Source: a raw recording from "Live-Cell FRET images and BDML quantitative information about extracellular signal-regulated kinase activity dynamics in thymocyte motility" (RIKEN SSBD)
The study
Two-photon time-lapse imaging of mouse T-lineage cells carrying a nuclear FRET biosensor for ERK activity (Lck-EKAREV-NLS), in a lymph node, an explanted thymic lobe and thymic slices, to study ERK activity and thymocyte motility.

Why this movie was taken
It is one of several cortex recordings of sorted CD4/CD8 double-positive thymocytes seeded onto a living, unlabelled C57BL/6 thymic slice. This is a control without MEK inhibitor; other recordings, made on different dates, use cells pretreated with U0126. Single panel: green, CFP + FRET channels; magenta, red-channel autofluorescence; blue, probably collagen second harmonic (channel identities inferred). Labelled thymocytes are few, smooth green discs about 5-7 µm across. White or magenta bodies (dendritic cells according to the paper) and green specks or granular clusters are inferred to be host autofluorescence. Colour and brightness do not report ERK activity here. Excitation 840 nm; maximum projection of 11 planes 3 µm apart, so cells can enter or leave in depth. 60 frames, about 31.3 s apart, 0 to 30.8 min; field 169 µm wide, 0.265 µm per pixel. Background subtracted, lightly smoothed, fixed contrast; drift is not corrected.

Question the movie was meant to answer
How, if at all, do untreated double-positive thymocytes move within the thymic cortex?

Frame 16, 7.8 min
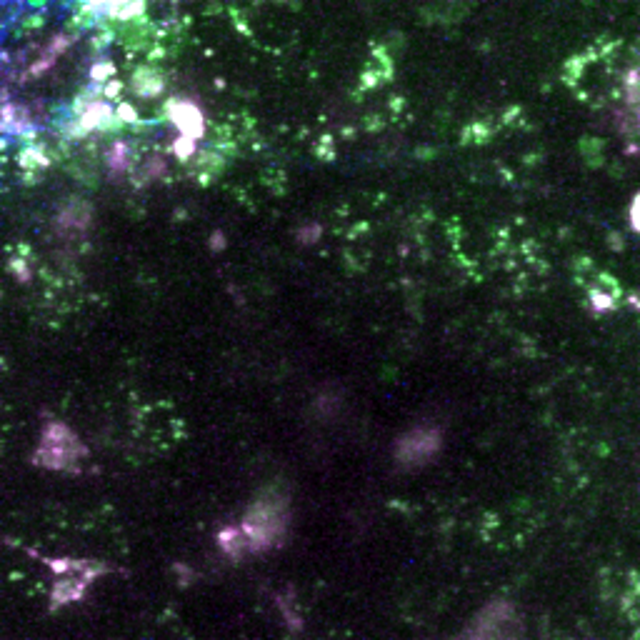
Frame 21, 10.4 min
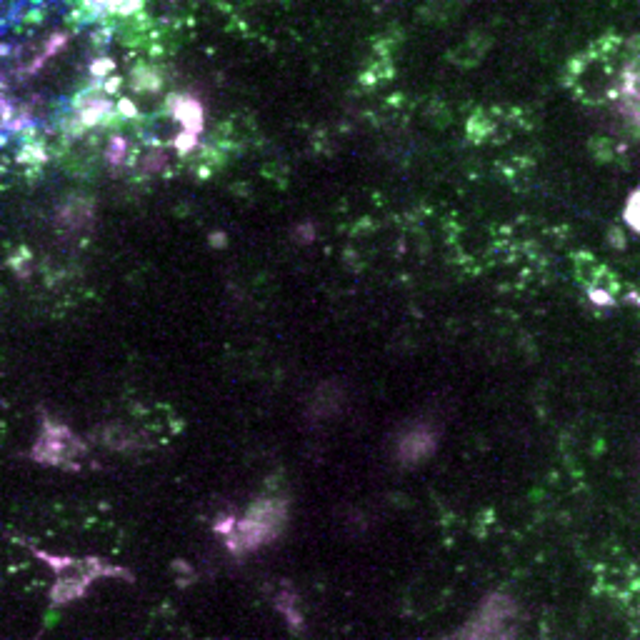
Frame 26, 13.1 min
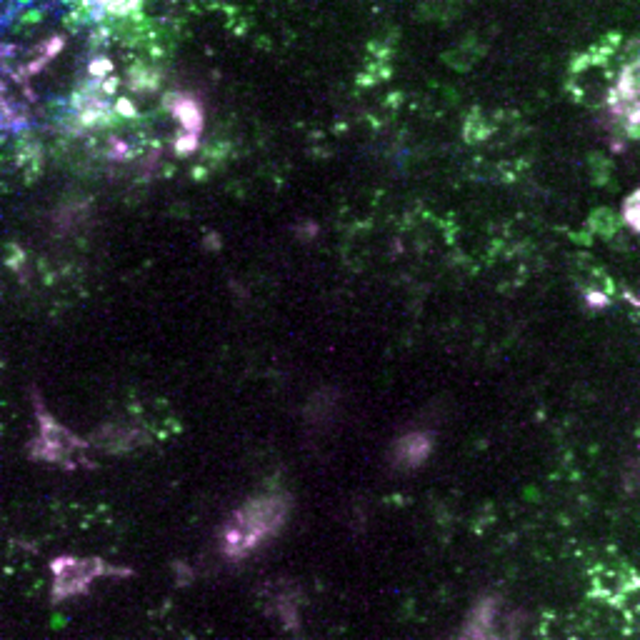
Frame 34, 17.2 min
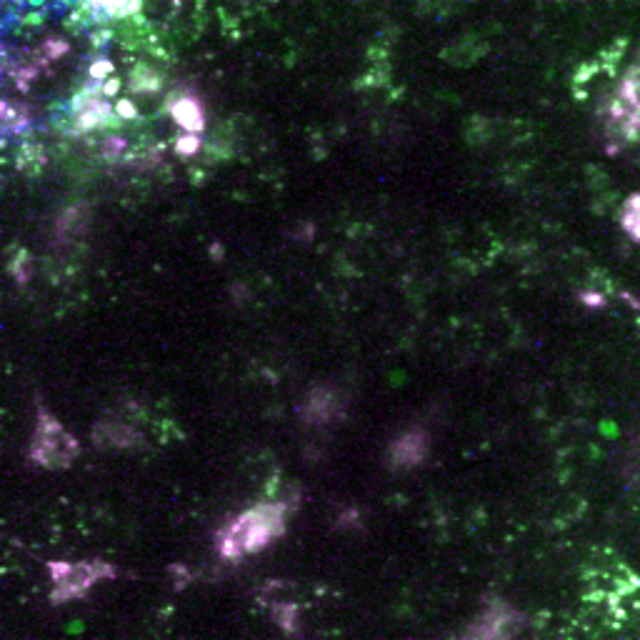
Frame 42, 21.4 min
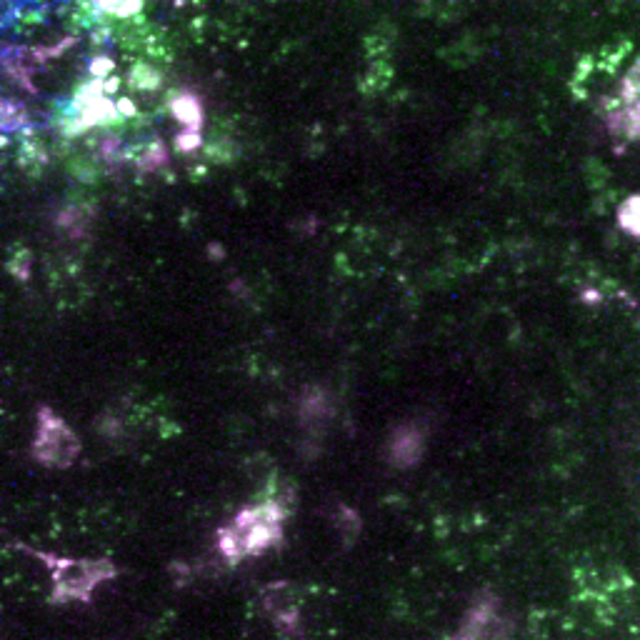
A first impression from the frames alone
One parked double-positive thymocyte accelerates into a fast, fairly straight run. Frames: a nucleus nearly still until 13.6 min creeps, then takes steps of about 12 and 10 µm per 31 s and exits, while every other labelled cell stays local. The speed builds over minutes rather than switching at once, and the nucleus is brightest at 16.7-17.2 min, so vertical movement may be hidden and true 3D speed may be higher. Known: positively selected thymocytes become faster and more directed as they gain CCR7. Inference: this could be a recently selected cell among unselected, slow ones, or the burst phase of an ordinary cell. Caution: at 16.7 min it lies within a few µm of a small stationary body, and the 17.2 min step coincides with a depth-like change in host cells, so the peak speed is less secure than the run itself.

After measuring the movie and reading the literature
One parked thymocyte starts a fast straight run
In a living slice of mouse thymus, one immature T cell that had hardly moved sideways for minutes sped up and left the view in a nearly straight line; it was the only one of 13 tracked untreated cell tracks to do so, and such stop-and-go movement is already known for these cells.

What could not be tested comes first: the raw z-stack, the FRET/CFP ratio and CD69/CCR7 staining are not available, so neither the cause of the run nor the stage of the cell is testable here.

What is seen is one cell. Of 13 control tracks in four movies, one exceeds 15 µm/min over two consecutive steps. Its nucleus moves at 1.9 µm/min in frames 22-27, then takes steps rising from about 2-3 µm to 5.7, 12.35 and 10.3 µm per 31 s and reaches the field edge at frame 35; frames 27-35 cover 37 µm net with straightness 0.90. Tissue moved by at most 0.4 pixel at the two fastest steps. The stationary body beside the path persists and nothing is left behind. A single switch in step size fits worse than a flat phase followed by a ramp, with or without frame 34, but two switches fit nearly as well and the test was devised afterwards on 13 steps.

Could the projection have made it? Vertical movement cannot create the lateral steps, so the run stands. It could, however, hide movement during the parked phase and shape the apparent ramp; the nucleus dims and then brightens. Frame 34 also has the movie's largest image change, so 24 µm/min is less secure than the 20 µm/min that follows. Two nuclei at different depths cannot be fully excluded.

In other movies, one U0126-treated cell runs at 10.4 µm/min (1 of 7 MEKi tracks). None of 6 tracks in three other controls does, but these hold few, dim cells. In this movie a second cell shifts about 8 µm around frames 24-25 and stops, so not every other cell stays local throughout.

The simplest explanation, inferred, is ordinary stop-and-go motility. It fits the source paper, PMC6277225, where overlaid cells are highly motile and DP speed falls weakly with ERK, and PMC8116051, where thymocytes pause during TCR signals. Against it, the run is rare here, and faster than quoted means (PMC4528182). A recently selected cell is possible, but speed alone is poor evidence for CCR7 (PMC10325719); a contaminating single-positive cell is possible too.

The paper's Fig 5D may include this cell as an average, judging by its caption. Nothing beyond this one trajectory is left as new. The decisive test is the raw z-stack and FRET/CFP ratio for frames 20-35: a ratio fall before acceleration would favour release from an ERK-linked pause.

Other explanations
1. Recently positively selected, fast DP cell (first reader), about 12%. For: speed range 12-16 µm/min after selection. Against: one short run, no CD69/CCR7 marker, medulla direction unknown; loss of CCR4 and/or CCR7 did not change speed of DP CD3lo CD69+ cells. The marker test cannot be run here. 
2. Peak exaggerated by a depth jump or lost time at frame 34, about 10%. For: largest image change there. Against: 10.3 µm in the next, ordinary interval. 
3. Vertical movement turning lateral, so that 'parked' and 'accelerating' are partly projection effects, about 8%. For: brightness falls then rises. Against: size is stable at 3.4-4.6 µm; z not available. 
4. Contaminating single-positive cell, about 8%. For: CD4-SP are faster. Against: no identifying feature. 
5. Two nuclei exchanged, about 2%. Against: one disc per frame, none left behind. 
6. Lateral drift: excluded.

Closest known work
Nearest: PMC8116051 (opened passages): thymocytes on slices pause during transient TCR/calcium signals and move faster in the nonsignalling part of the same track. Same: stop-go within one cell. Differs: TCR-transgenic cells with a calcium readout. What is left as new is only this one trajectory. 
PMC6277225 (opened): the source; ERK-linked motility and average DP speeds; no individual event of this kind in the text read. 
PMC4528182 (opened passages, review): 6-8 µm/min before, 12-16 after positive selection; population means. 
PMC3660248 (opened passages): single cortical cells arrest with calcium rise on peptide; the opposite transition. 
PMC10325719 (opened passages): chemokine receptor loss does not change speed of early post-selection DP cells.

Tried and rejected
Tissue drift. Confusion with the stationary granules. Nuclear elongation as a sign of heading: axis and heading disagree (145° against 64° at frame 34), so not used. Blue signal on the nucleus at frame 33 (53 against 22-33) is a single-frame event at saturation. First detector missed dim cells elsewhere; a looser tracker replaced it and its tracks were checked as thumbnails.

